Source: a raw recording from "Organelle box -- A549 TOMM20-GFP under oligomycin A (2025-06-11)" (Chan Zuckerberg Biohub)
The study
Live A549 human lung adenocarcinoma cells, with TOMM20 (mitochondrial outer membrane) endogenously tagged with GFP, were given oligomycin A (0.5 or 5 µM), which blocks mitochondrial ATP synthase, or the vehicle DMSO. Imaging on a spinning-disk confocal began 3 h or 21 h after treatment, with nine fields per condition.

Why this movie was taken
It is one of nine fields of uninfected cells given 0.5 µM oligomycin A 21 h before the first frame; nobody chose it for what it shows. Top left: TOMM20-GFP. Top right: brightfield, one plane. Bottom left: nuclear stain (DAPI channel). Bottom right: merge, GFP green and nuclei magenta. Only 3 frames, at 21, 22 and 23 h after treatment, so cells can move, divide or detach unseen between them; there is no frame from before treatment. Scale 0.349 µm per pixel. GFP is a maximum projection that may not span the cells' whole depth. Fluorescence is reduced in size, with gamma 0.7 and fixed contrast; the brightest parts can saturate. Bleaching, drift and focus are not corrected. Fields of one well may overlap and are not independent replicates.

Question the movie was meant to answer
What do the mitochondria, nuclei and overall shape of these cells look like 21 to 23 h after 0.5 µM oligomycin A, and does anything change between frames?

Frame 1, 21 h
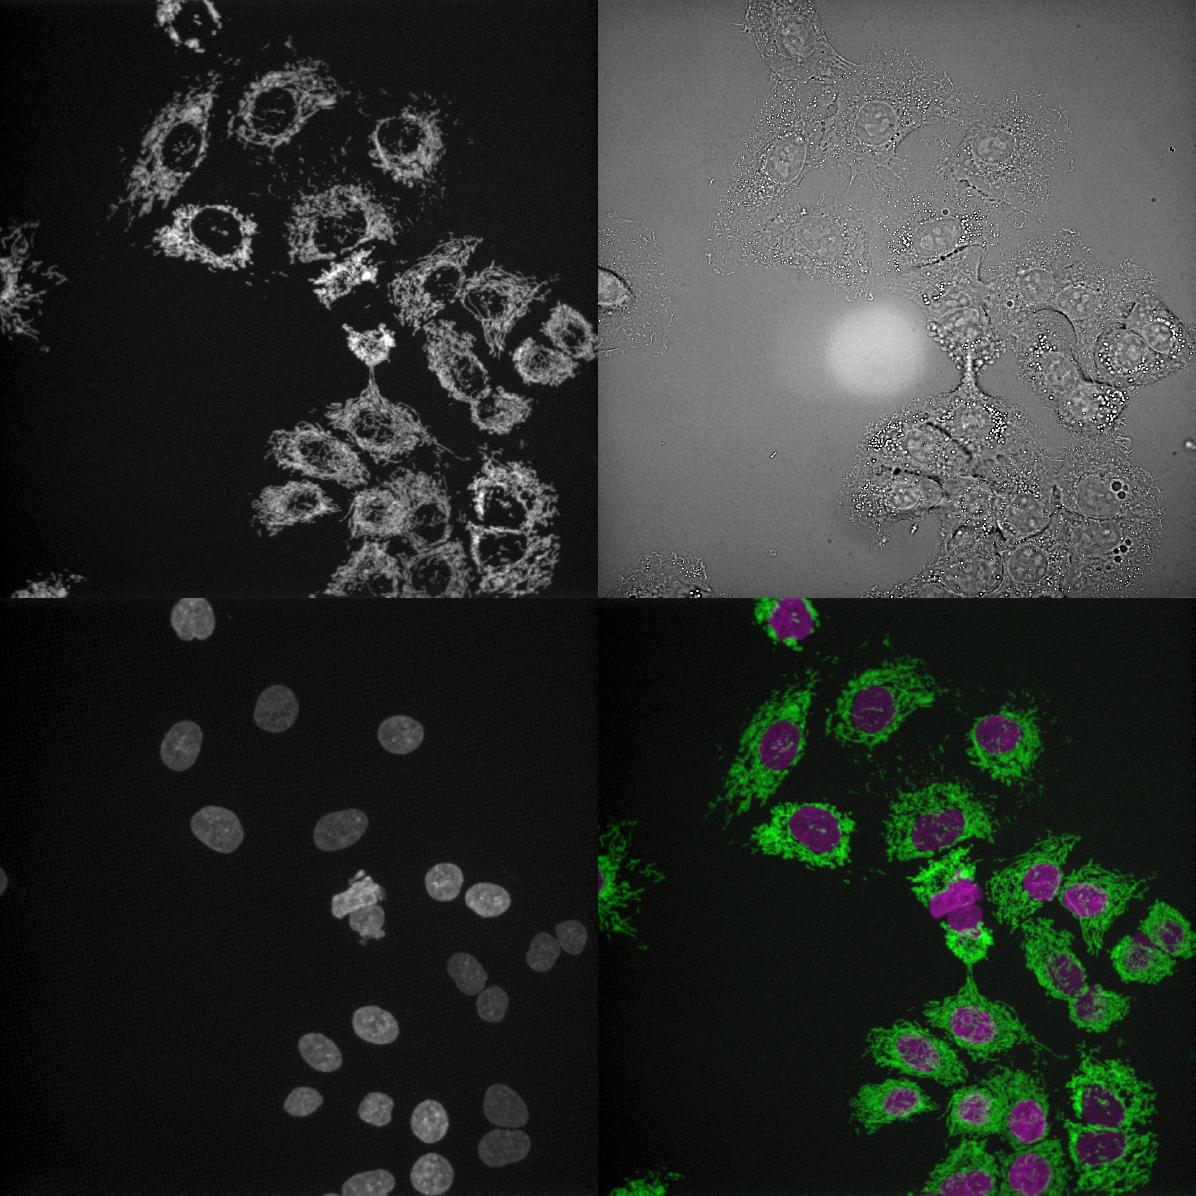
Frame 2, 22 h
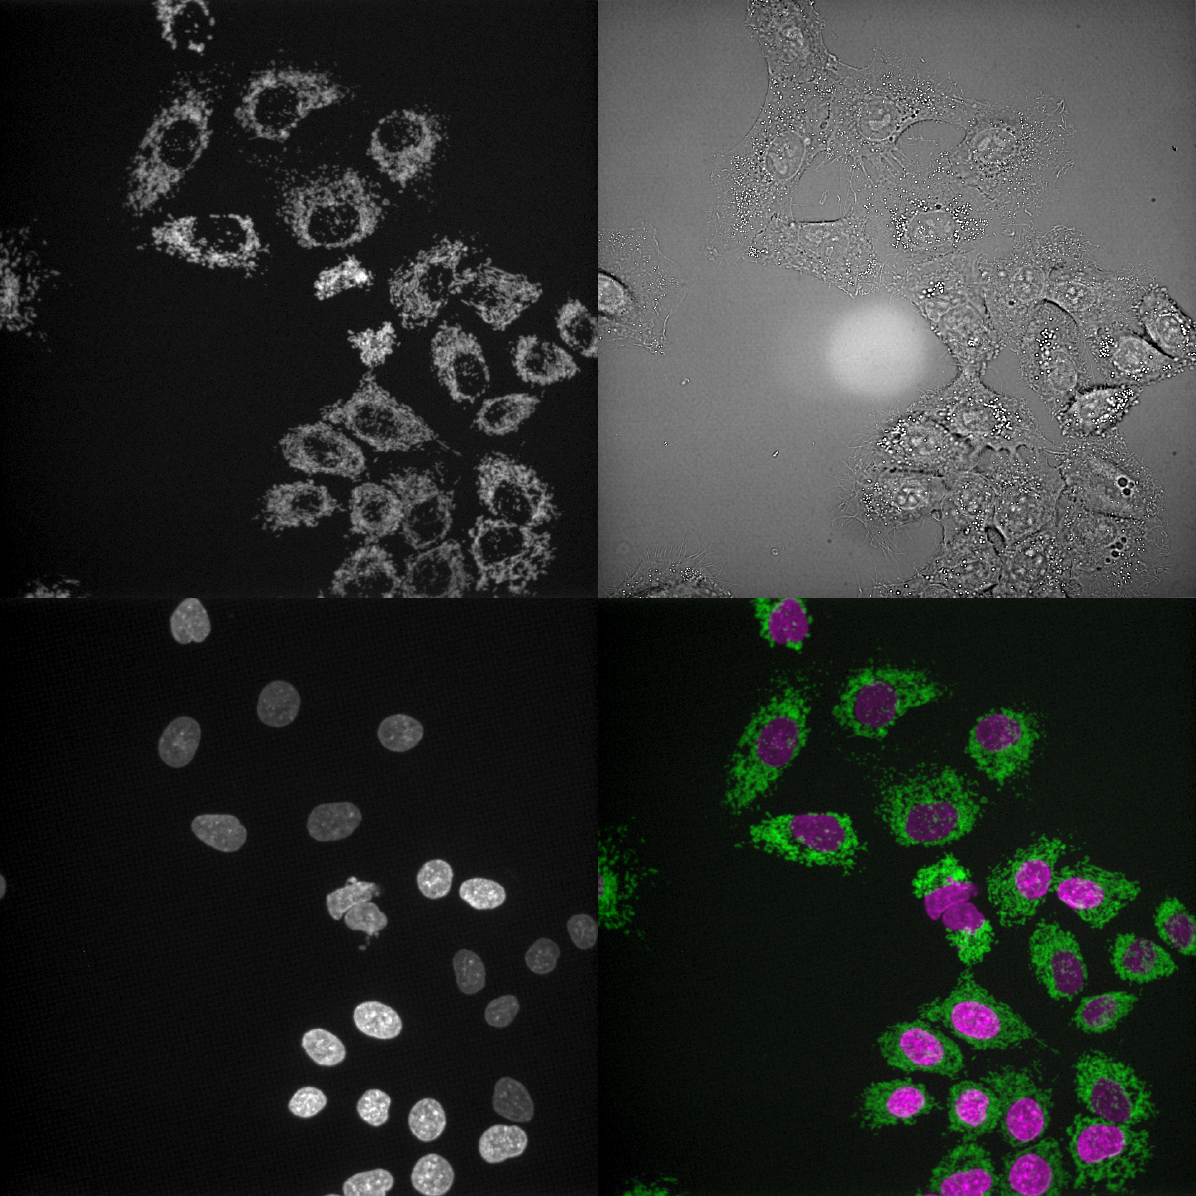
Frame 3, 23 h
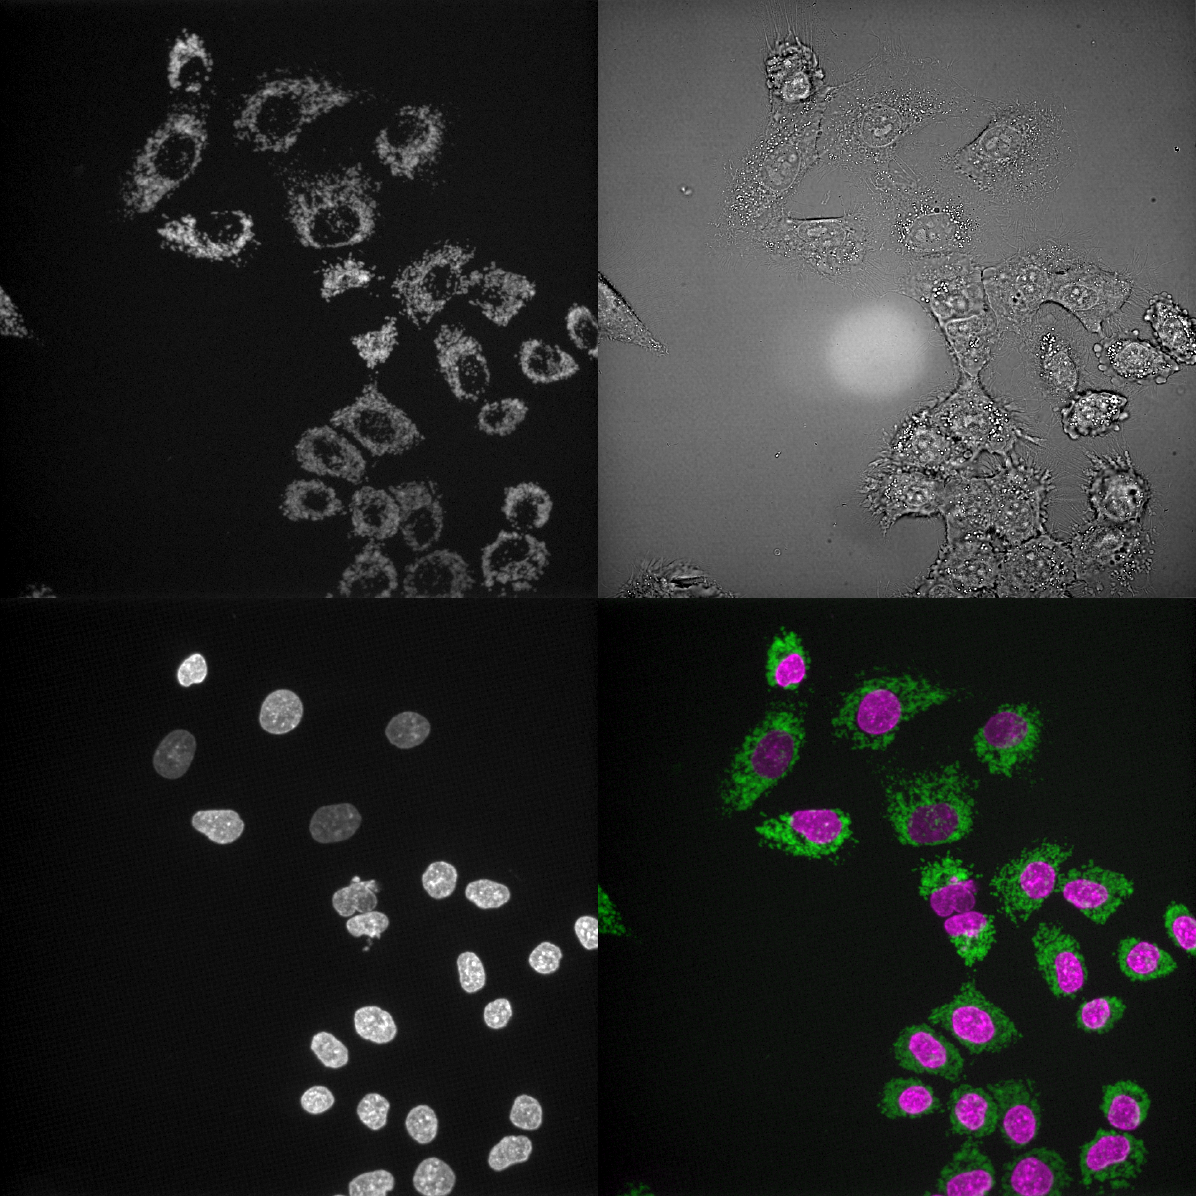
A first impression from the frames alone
Abnormal pair has a mirror layout: satellites and mitochondria lie on the outer, pole-facing sides. Seen: two nuclei abut. Small stained pieces lie mainly beyond their outer sides (above the upper nucleus, below the lower) rather than between them, and dense mitochondria cap the two opposite ends. The layout lasts all three frames, while the lower nucleus becomes a flattened body pressed against a sharp boundary. Established: chromosomes stranded near spindle poles can end up in micronuclei on the polar side, whereas lagging anaphase chromosomes usually leave pieces between daughters. Inference: the pair may be daughters of a division with unaligned polar chromosomes, perhaps in cells short of ATP, rather than cells with random nuclear damage. No division was filmed, so the origin is unknown and the drug may not be involved.

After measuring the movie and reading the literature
Neighbouring nuclei with DNA fragments on outer sides
In one pair of touching cells, probably sisters from a faulty division, most small extra pieces of nuclear material lie on the sides facing away from each other, where the mitochondria also gather, and nothing here shows that the drug caused it.

The origin of this pair cannot be tested here: no division was filmed, no centrosome was marked, and the z-stack is not in the files. What follows is one pair of cells in one field.

In the middle of the field two cells sit against each other with nuclei almost touching and a brightfield line between them. Small stained pieces lie mostly on the sides facing away from the partner: by eye on the overlay, 3 of 4 in frame 1, all but one in frame 2 and all in frame 3, with none seen between. The exception is a blurred piece at the upper right, lateral at 21 and 22 h. My first automatic score, near 100% outer, did not hold when settings changed: 34 of 47 detections with the smallest disk, and lower with larger ones. Most of the 'inner' detections are corners of the nuclei. The nuclei overlap in projection in the first two frames, so hidden inner pieces could make the layout look more one-sided than it is.

The mitochondria form two opposed caps, with 92-96% of nearby TOMM20 signal on the outer half against about 75% of area. A dividing DMSO cell left daughters with mitochondria on their far sides as well, so caps fit a sister relation without drug. They are not general: only 3 of 12 other abutting pairs had clear caps in both cells, none as strong as this pair, and neither of the two DMSO pairs had them. The daughters in DMSO had no satellites.

No other pair in five movies showed the full pattern (by eye). A DMSO field at 3 h has one micronucleus, judged by eye, outside one of two abutting nuclei in all three frames, and lobed nuclei are common in DMSO.

I favour sisters (about 70%) from a division with stray chromosomes or fragments (about 55%); polar chromosomes in particular are only about 35%. Such chromosomes can become micronuclei, and those beyond the spindle zone become wrapped in membranes and missegregate. Yet one study found that misaligned chromosomes made micronuclei less often than lagging ones. Nuclear buds are the main rival, since most pieces touch the nucleus.

Nothing ties this to ATP shortage: there is no rate, and 5 µM was not opened. The lower nucleus flattens with almost unchanged area, and its brightening accompanies a rise across the field, so it is no evidence of added DNA. The record has no paper. The z-stack, and lineage films with a centrosome marker, would decide.

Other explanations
1. Buds or herniations of the nucleus formed after division on the organelle side, about 25%. For: most pieces touch the nucleus and change shape between hours; lobed and tailed nuclei occur in DMSO. Against: at least one piece is detached below the lower nucleus.
2. Lagging, bridge or acentric material that ended up outward because the contact face leaves no room, about 15%. For: almost no cytoplasm between nuclei (GFP near floor, a check profile); the lateral piece. Against: none seen near the boundary in frame 3.
3. Non-sister neighbours, or random nuclear damage or early death, about 10%. For: other cells round and bleb by 23 h. Against: matched abnormality in these two; both nuclei keep their area.
4. Projection artefact: the pieces themselves are real (three frames, frame 1 unsaturated), but overlap in frames 1-2 could hide inner pieces, so the one-sided layout could be partly produced by projection. Frame 3 has only a small gap.
5. Oligomycin as the cause: untested. One pair in one field gives no rate; lobed nuclei and a micronucleus occur in DMSO.

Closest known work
Nearest opened: PMC9066052 (passages): misaligned chromosomes beyond the spindle exclusion zone are wrapped in endomembranes and promote micronuclei, also spontaneously ensheathed in HeLa; mitochondria lie outside the zone. Same: a route putting stray chromosomes among organelles outside the spindle. Differs: mitosis filmed, mainly CENP-E inhibition, no oligomycin. Left as new here: only the description of one mirror pair with pieces inside mitochondrial caps.
PMC9101661 (opened, passages): review; unaligned polar chromosomes can yield micronuclei in one daughter, different from those of the cleavage furrow. Differs: no mitochondria, no mirror pair.
PMC10082326 (opened, passages): review; misaligned chromosomes that satisfy the checkpoint often missegregate directly and have the highest probability of forming micronuclei, citing Gomes 2022 (PMC9559752, tried, not readable).
PMC10035514 (opened, passages): the contrary result, misaligned chromosomes form micronuclei less often than lagging or bridge chromosomes.
PMC8605325 (opened, passages): scores missegregated chromosomes by spindle position, including polar.
PMC11693568 (opened, passages): CENP-E loss gives misaligned chromosomes and micronuclei.
PMC11884723 (opened, passages): paraquat or Akt3 loss links mitochondrial dysfunction to micronuclei in endothelium.

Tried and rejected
A check's automatic pair finder included false pairs and oversplit nuclei; its values were leads only. The 12 comparison pairs of a check were taken from it by me, not at random, and their kinship is unknown. A check's watershed failed for the main pair in frame 2 and was replaced by a manual split. A check's near-100% outer score did not survive changed settings and is narrowed. A check's count of small bodies missed the main pair's pieces, so no micronucleus rate by condition is claimed. A check did not isolate the DMSO micronucleus; its position is read by eye from a check. Stain as DNA content was rejected. The 5 µM movie could not be opened; a last search on oligomycin and mitosis was refused.

